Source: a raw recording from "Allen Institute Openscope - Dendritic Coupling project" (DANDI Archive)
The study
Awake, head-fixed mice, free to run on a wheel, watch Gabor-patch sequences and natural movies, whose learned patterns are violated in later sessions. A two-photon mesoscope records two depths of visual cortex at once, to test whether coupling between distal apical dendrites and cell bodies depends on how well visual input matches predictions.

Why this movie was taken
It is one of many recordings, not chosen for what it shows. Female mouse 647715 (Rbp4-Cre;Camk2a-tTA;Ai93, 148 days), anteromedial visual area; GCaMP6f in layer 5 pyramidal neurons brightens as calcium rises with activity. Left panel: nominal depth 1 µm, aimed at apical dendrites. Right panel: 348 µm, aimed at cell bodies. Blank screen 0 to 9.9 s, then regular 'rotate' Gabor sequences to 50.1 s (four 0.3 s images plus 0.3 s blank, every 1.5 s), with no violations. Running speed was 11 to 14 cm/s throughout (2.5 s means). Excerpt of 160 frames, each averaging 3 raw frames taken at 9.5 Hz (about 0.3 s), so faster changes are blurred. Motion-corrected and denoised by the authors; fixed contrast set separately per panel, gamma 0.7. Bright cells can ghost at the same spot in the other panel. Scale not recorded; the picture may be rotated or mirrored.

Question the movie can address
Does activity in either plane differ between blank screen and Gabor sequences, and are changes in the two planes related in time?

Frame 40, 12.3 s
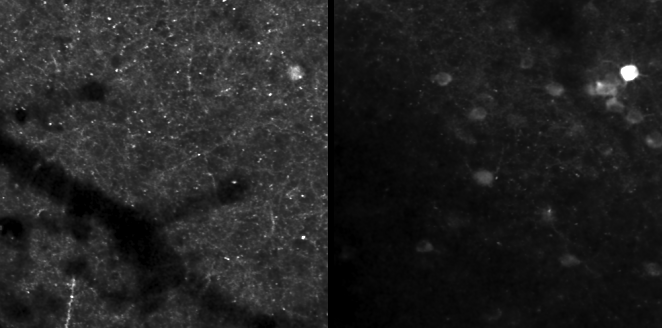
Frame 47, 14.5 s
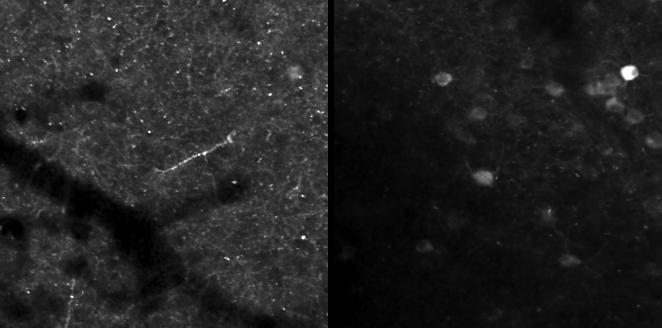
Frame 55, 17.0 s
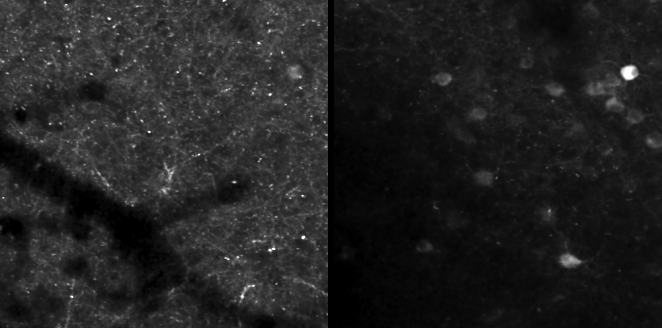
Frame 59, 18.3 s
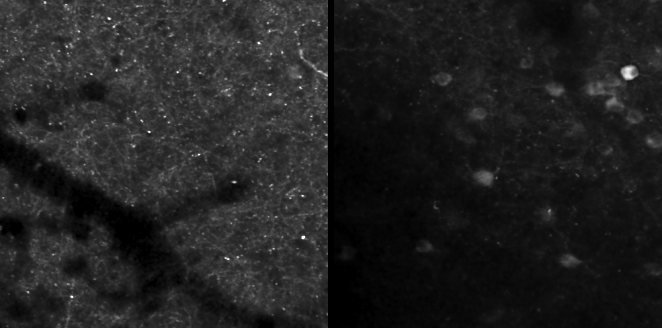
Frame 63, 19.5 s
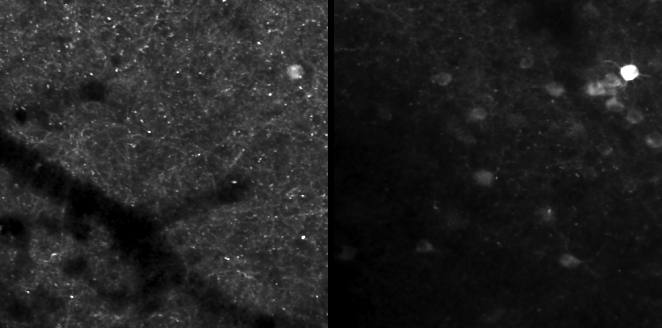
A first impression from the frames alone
A distant superficial process follows one soma burst by burst, so both ends of one layer 5 neuron may be in view. Seen: the bent process filled with nine of the soma's eleven bursts, went dark when the soma rested from about 29 to 35.6 s, and filled again when it burst at 35.9-36.3 s. It rose no later than the soma and cleared sooner. The earlier measured correlation was about 0.86, and at most 0.37 when shifted in time. Established: a thin branch clears calcium faster than a thick soma. Inference: this is a tuft branch of the same neuron. An axon or a second neuron sharing its input is less likely but not excluded, because no trunk was traced.

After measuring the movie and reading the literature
Surface process follows one deep neuron across days
In one mouse, all 14 sharp calcium rises in a thin process near the brain surface, over two recordings four days apart, came with a burst of the same deep cell body (which also burst 5 times without it), so the two are probably, but not provably, parts of one nerve cell.

Layer 5 pyramidal neurons send a trunk to the brain surface, where it branches into a tuft. Whether the tuft follows the cell body is what these two-plane recordings were made to ask. The first reader saw a bent superficial process light up with one deep soma, far from that soma's ghost.

First, what is missing. No trunk can be traced and the full-rate session was not available, so one-cell identity is untested. One test came out against the reading: four days later only the lower piece of the process was re-found; the upper and middle pieces were not (0.05-0.11 at the predicted place). A change of nominal depth from 1 to 8 um may explain that, but I cannot show it.

The observation itself holds, for one soma and one process. On day 148, 8 of 8 sharp process onsets came with the soma, and on day 152, 6 of 6; shifted controls reached at most 5 and 4. In reverse, 14 of 19 soma onsets had a process onset. Correlation is 0.83, against at most 0.36 when shifted, and 0.75 and 0.81 on held-out halves. It survives removal of other deep spots and panel means (0.74 and 0.81). Of 43 deep spots, the next best reaches 0.40. Other measurements weaken it: slow process signal without a soma onset in 4 and 8 frames, and 48% of process variance on day 148 shared with other spots and panel means.

Excerpting could not create the pairing, which appears in two separate excerpts. Denoising, crosstalk and the display are unlikely to: the deep panel is nearly flat at those pixels and the background ring does not follow. But 0.3 s averaging hides which end leads, and clipping exaggerates how long the soma stays bright. Faster clearing survives comparison with the ghost.

On day 152 the lower-piece mask matches the soma at 0.70-0.72 at the registered position; the best placement over 20 px away reaches 0.52. The mouse ran at about 13 cm/s on the first day and about 2 on the second. On day 151 the soma was nearly silent, so nothing was tested.

I put a tuft branch of the same neuron at 72%, another co-active neuron at 17%, an axon of the same neuron at 9%. Francioni and colleagues already showed high coupling, slower somatic kinetics and somatic events lost in the tuft in awake mouse V1 (PMC6974354). What is left as new is a single example in area AM, with part of the branch re-found after four days. Several-fold differences in branch signal for similar somatic events deserve full-rate data, but may be clipping, averaging or focus.

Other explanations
1. Process of another neuron sharing input, with its soma perhaps outside the field, about 17%. For: clustered neighbours; 48% of process variance on day 148 shared with other spots and panel means; slow process rises without the soma; only the lower piece replicates. Against: partial correlations of 0.74 and 0.81 remain; no other deep spot exceeds 0.41 on either day; the pairing holds at two running speeds.

2. Axon of the same neuron in layer 1, about 9%. For: thin and beaded; layer 5 axons reach layer 1 (established knowledge). Against: 5 of 19 soma onsets had no sharp process onset, where an axon should follow spikes; but clipping and averaging prevent equating these events with strong bursts.

3. Crosstalk, movement, denoising or averaging, about 1-2%. Against: deep-panel signal at the process pixels is 17 times less variable; ring and background do not follow; the lower piece moves with the tissue between days.

4. Chance from searching a panel, below 1%: map-wide shift nulls, held-out halves and second day.

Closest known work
Nearest: PMC6974354 (Francioni 2019; opened, passages read). Same: two-plane calcium imaging of layer 5 compartments in awake, running mice; high coupling (peak-amplitude r soma-trunk 0.74, trunk-tuft 0.92, sibling tuft branches 0.92); somatic events lost in the tuft (estimated 39%); slower somatic kinetics. Different: V1 not AM, sparse labelling with reconstruction, planes 170 um apart imaged semi-simultaneously. Left as new: one example in AM from dense labelling, with part of the branch re-found four days later (not seen in the passages I read).

PMC10860604 (opened, passages read): same stimulus family and programme; dendrites and somata not from the same cells.

PMC13537764 (opened, passages read): layer 5 tufts and somata in frontal cortex over learning; no soma paired with its own branch in the passages read.

PMC11677229 (abstract only): tufts tracked over learning in barrel cortex.

Beaulieu-Laroche 2019: known only as cited in PMC6974354 and PMC10860604; not opened.

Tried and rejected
Raw correlation maps: chance clusters reach 130 px against 160 px for the real one, so I relied on frame-to-frame changes, held-out halves and day 152. The whole process as a replicated object: rejected, since only the lower piece is re-found; placements of the upper and middle mask scored 0.75 only when shifted far enough, about 46 px down, to approach the lower-piece site. My first draft said the six best coarse placements lay within 10 px of prediction; one is about 17 px away, corrected by the finer search in a check. Displayed soma decay as a kinetic measure: rejected because of clipping; the ghost was used, though some of its pixels also clip. Other superficial segments near (300,73) and (80,190): too weakly matched to assign. Census of active somata with a superficial partner above the shift null: 4 of 6, 4 of 7, 3 of 6 per movie; contaminated neighbours and few-event cells, so no rate is claimed. Dendrite-first on day 152: a slow process rise at frames 37-39 precedes the soma, but another dendrite is lit nearby.

